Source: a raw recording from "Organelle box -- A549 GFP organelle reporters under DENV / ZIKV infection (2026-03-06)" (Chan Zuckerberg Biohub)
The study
Live A549 human lung adenocarcinoma cells, each well carrying one GFP-tagged organelle marker, were imaged in 3D every 6 h on a spinning-disk confocal under four conditions: two uninfected wells, Dengue virus and Zika virus. The collection allows organelles and cell appearance to be compared with and without infection.

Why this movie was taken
It is one uninfected control field, from well B6, of 17 control fields filmed with this marker (wells A6 and B6). Left panel: GFP-tagged PEX3, a peroxisome marker, as the archive's maximum projection, which may not span the whole cell depth; it is shown reduced in size, with gamma 0.7 and fixed contrast, and the brightest parts can saturate. Right panel: label-free phase of the same field, reconstructed from brightfield, one plane. Scale 0.353 µm per pixel. There are only 4 frames, at 0, 6, 12 and 18 h after the first; filming began a few hours after virus was added to the infected wells. Cells can move, divide or detach unseen between frames. Bleaching, drift and focus are uncorrected. The field was not chosen for what it shows and may be uneventful.

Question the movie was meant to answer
Without virus, what do the distribution and brightness of the PEX3 signal, and the number, shape and arrangement of the cells, look like over 18 h, as a baseline for the infected wells?

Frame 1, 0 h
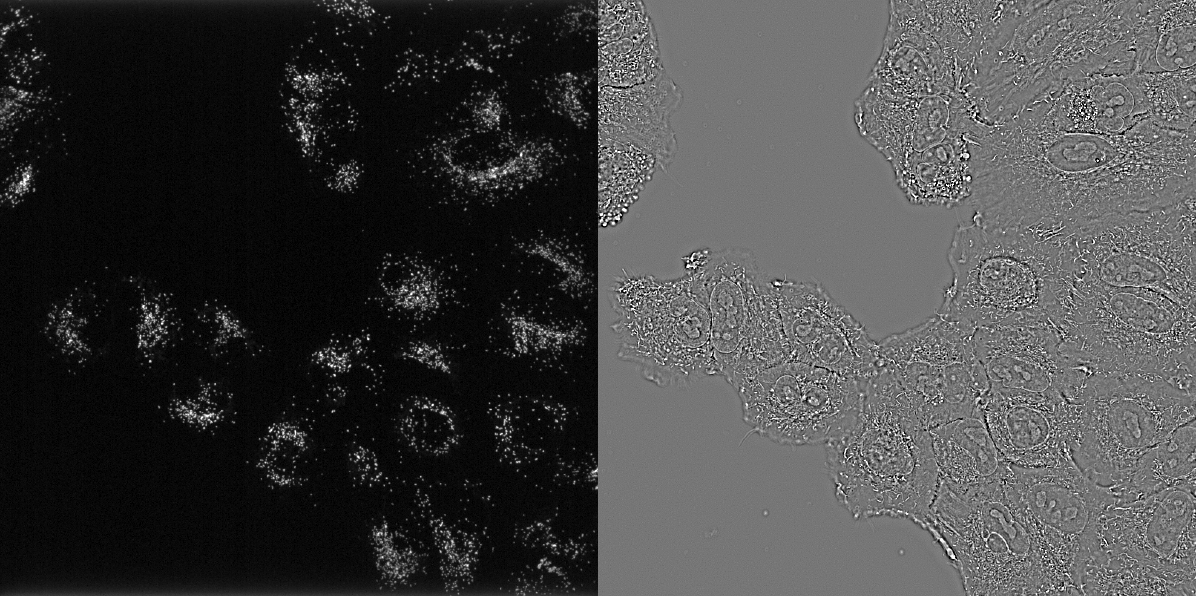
These A549 cells are growing as an epithelial island that has not yet filled its substrate, and their peroxisomes are in the ordinary scattered state. PEX3 sits in the peroxisomal membrane, where it docks PEX19 carrying newly made membrane proteins, so each GFP dot probably marks one peroxisome or a tight cluster. These organelles oxidise very-long-chain fatty acids, help make ether lipids and break down hydrogen peroxide. Cells keep up their number by growth and fission, balanced by pexophagy, and motors move them along microtubules. In other work, peroxisomes also carry MAVS for antiviral signalling, and flavivirus infection lowers peroxisome number; the Dengue and Zika capsids bind PEX19, but in A549 cells a Zika capsid that cannot bind it still causes the loss [PMC8874546]. This uninfected field gives the baseline for such a loss.

Now nearly every cell holds many separate puncta, concentrated around the nucleus as rings, crescents or one-sided clusters and thinning toward the periphery. That probably reflects microtubule organisation and the thicker cell centre. Neither long tubules nor a strong diffuse cytosolic signal is evident, which fits tagged PEX3 reaching its membrane. Signal differs between cells, through expression, peroxisome number or projection depth. Phase shows flat, spread cells with clear nuclei and nucleoli, thin lamellae at free edges and a tongue of cells reaching into the gap; no cell is obviously rounded for mitosis.

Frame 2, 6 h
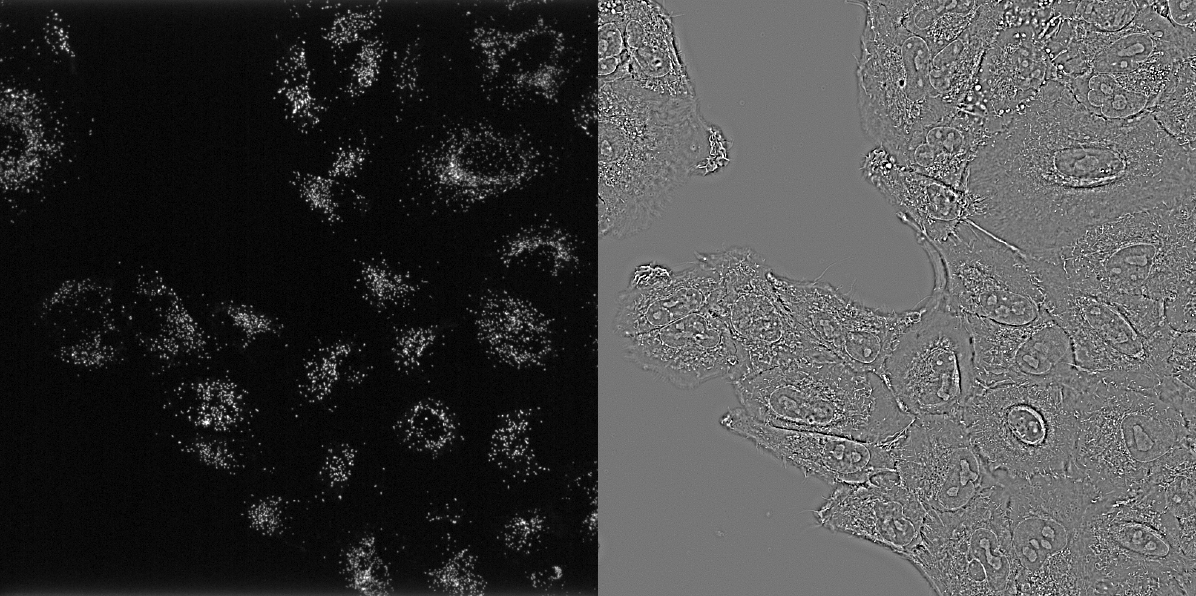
The epithelial island is remodelling by migration, spreading and probably division while its cells keep an ordinary scattered peroxisome population. Cells along the lower free margin have extended into the gap, one as a long, pointed cell, and a cell in the separate patch has flattened into a broad lamella; open substrate has fallen from about a third to a quarter of the field. Between the tongue and the upper group, cells now border a smooth concave edge with thin, taut-looking processes. That suggests actomyosin tension along the margin, or trailing processes left by moving cells; 6 h sampling cannot separate these.

The cell at the tongue's tip has probably divided. One nucleus beside one PEX3 cluster has given way to two nuclei either side of a new straight border, each with its own cluster on the outer side, while the neighbouring cell keeps its place. The two clusters together carry about the signal of the earlier one, as expected if daughters shared out the parent's peroxisomes. The division itself fell between frames.

Peroxisomes also rearrange inside cells that do not divide. In the large flat cell, the PEX3 cloud has shifted about 10 µm around the nucleus at unchanged total signal, probably through microtubule transport and cell repolarisation. Another cell deeper in the island keeps its perinuclear ring. Puncta remain discrete, with no field-wide loss or tubulation.

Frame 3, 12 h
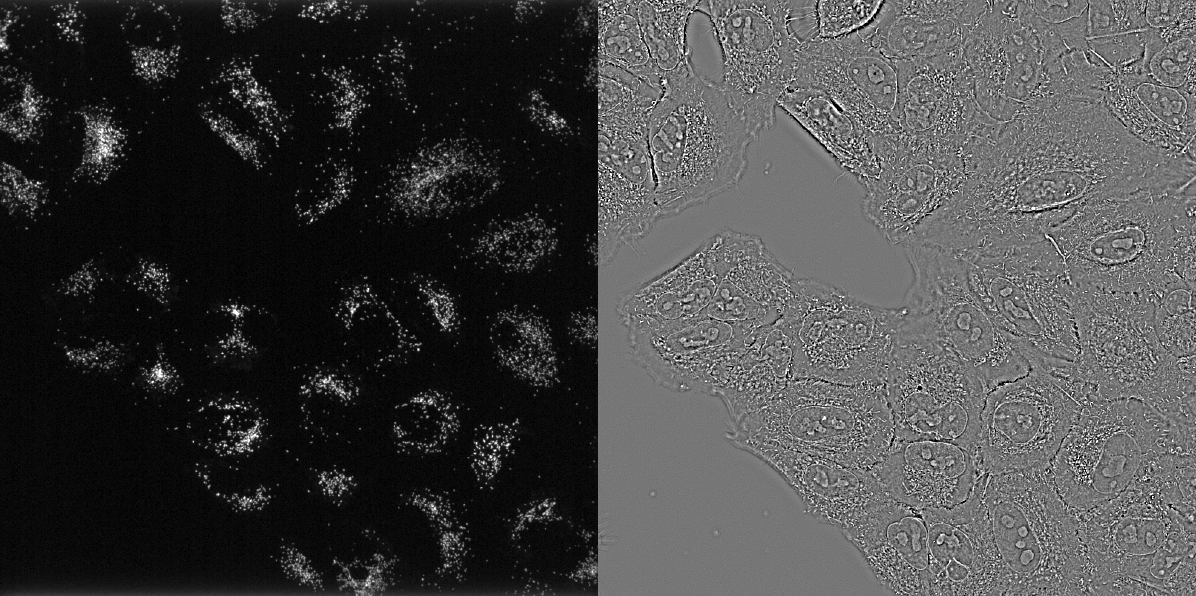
The uninfected epithelium is closing its gap by collective spreading, and its peroxisomes are reorganising without evident loss. The separate patch has advanced and now meets the upper island, leaving a small lens-shaped hole between them; open substrate is down to about a sixth of the field. More PEX3-bearing cells occupy this patch; arrival from outside the field or unseen division could explain that. Lamella has replaced the thin processes along the concave edge, so they were transient. The lower margin, ragged at 6 h, is smoother, probably because neighbours caught up or protrusions retracted.

Division probably contributes as well. In the tongue, the cell behind the tip pair seems to have become two, with neighbouring nuclei and PEX3 clusters on their outer sides; one of those clusters is a tight focus. Together they hold roughly the PEX3 signal of the single cell at 6 h.

PEX3 puncta still look discrete, but their arrangement has changed with cell shape. An elongated cell at a straight free edge holds them in a band parallel to that edge. One tongue cell has two clusters joined by a narrow bridge across its nucleus, while others keep rings or crescents. Microtubule transport around repositioned nuclei is the likely cause. Tight clustering therefore occurs without virus, so clustering alone would not indicate infection.

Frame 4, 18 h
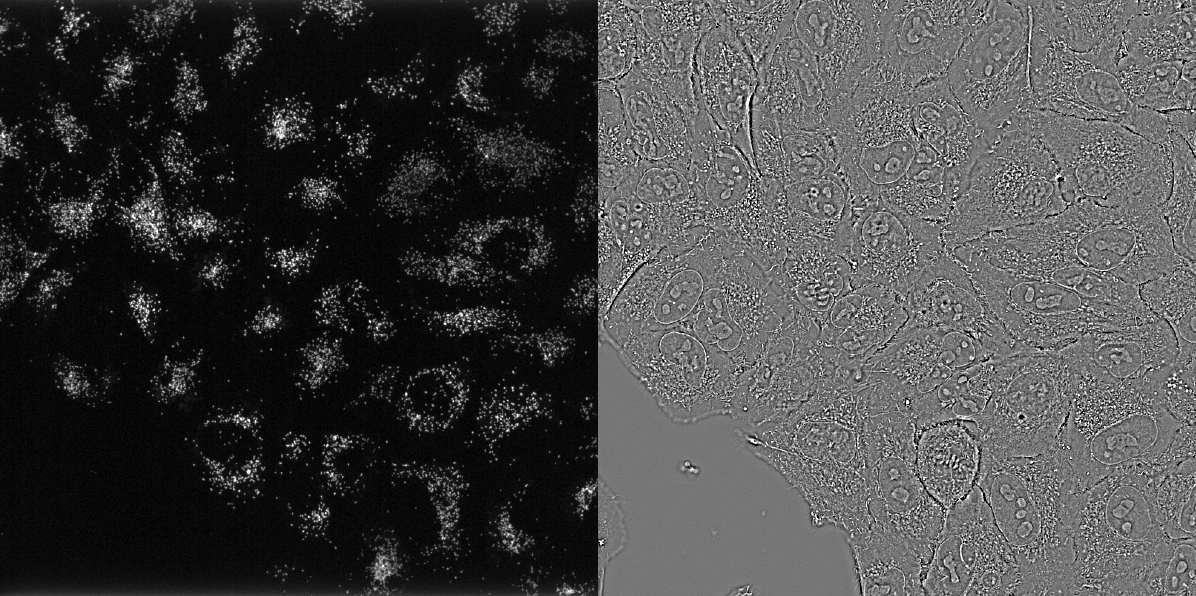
The uninfected epithelium has closed its upper gap and is still dividing. Cells from both sides now meet where open substrate lay at 12 h, and the small lens-shaped hole has gone too. Only the lower gap remains, about a tenth of the field, bordered by smooth lamellae, while another cell's edge reaches into it from outside the field. The closed region holds more nuclei, and many of its cells are narrower and packed together, probably through both inward migration and division.

One compact, strongly outlined cell lower in the sheet is very probably in mitosis, near metaphase. Its nuclear envelope and nucleoli are gone and short rods, which look like condensed chromosomes, line up across its middle. Its PEX3 puncta stay discrete but are kept out of the chromosome and spindle region, most of them in a crescent to one side. In other work, losing the peroxisome-division factor PEX11β is linked to misplaced mitotic peroxisomes and tilted spindles [PMC5888202].

Where the large flat cell lay, two neighbours now share a clear border, each with a smaller nucleus and a dimmer, dispersed PEX3 cloud. Together they hold about 90% of the earlier cell's signal, so they are probably daughters that split its peroxisomes, although neighbour exchange is not excluded.

PEX3 remains punctate, with compact clusters in the crowded cells and a ring still present deeper in the sheet. The 18 h baseline is therefore crowding, division and peroxisome rearrangement without evident field-wide loss.

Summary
Uninfected A549 cells remodelled from an open epithelial island into a nearly continuous sheet while keeping a punctate peroxisome population. PEX3 marks the membranes of organelles that handle very-long-chain fatty acids and peroxide. Microtubule motors probably set where these organelles lie in each cell.

At 0 h, spread cells bordered a wide gap, with puncta in perinuclear rings, crescents or one-sided clusters. By 6 h, cells had extended into the lower gap and formed a concave edge with thin processes; the tongue's tip cell had probably divided, and the large flat cell's PEX3 had shifted around its nucleus. At 12 h, broad lamella had replaced those processes and the separate patch had met the upper island. By 18 h, the upper gap had closed and cells were narrower and more crowded, leaving only the lower gap. Open substrate fell from about 33% to 27, 17 and 9% of the field.

Peroxisomes followed these changes, forming bands in elongated cells and compact clusters in many crowded ones. Migration, spreading and division built the sheet: one cell at 18 h is very probably near metaphase, and several pairs look like recent daughters.

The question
The movie answers this in good part. All four frames show discrete PEX3 puncta, mostly near nuclei, with no field-wide loss or tubulation. Detected puncta rose from about 1,650 to 2,560, mainly because cells covered more of the field and became more numerous (roughly 30 to 50 nuclei by eye). Per cell-covered area, puncta stayed within about 7% of the start until 12 h and were about 14% higher at 18 h, while total signal stayed within about 7%. The other three control fields checked, from both wells, behaved alike: puncta per covered area ended 11–16% higher and cover grew in all. Brightness varies among cells, dense clusters hide some puncta, and the projection, gamma and uncorrected bleaching mean these are not true peroxisome counts or PEX3 levels. Cells change from spread, with free margins (0–6 h), to merging (12 h) and crowded (18 h). Clustering, crowding and division are therefore part of the uninfected baseline; the full set of 17 fields would be needed for its normal range.

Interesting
1. The large flat cell's place is taken at 18 h by two neighbours whose PEX3 signal adds up to about 90% of the earlier cell's, and the tongue's probable daughters also roughly sum to their parent. Division seems to share out the existing pool before growth restores it. Confidence is moderate; minute-scale imaging with a nuclear marker and per-cell puncta counts would test it.

2. A cell deep in the sheet appears to keep a perinuclear PEX3 ring in all four frames, while cells near the closing gap rearrange theirs. Stable neighbours may preserve microtubule layout. The ring is clear, but its cause is a guess; labelling microtubules and centrosomes, then briefly depolymerising microtubules, would test it.

3. The concave upper gap closed between 12 and 18 h, while much of the lower margin advanced little. Closure may depend on edge geometry, through opposing lamellae or an actomyosin cable, although cell supply could differ too. The asymmetry is fairly certain, the mechanism is not. Actin and myosin imaging in patterned gaps, with Rac or myosin inhibition, would distinguish these.

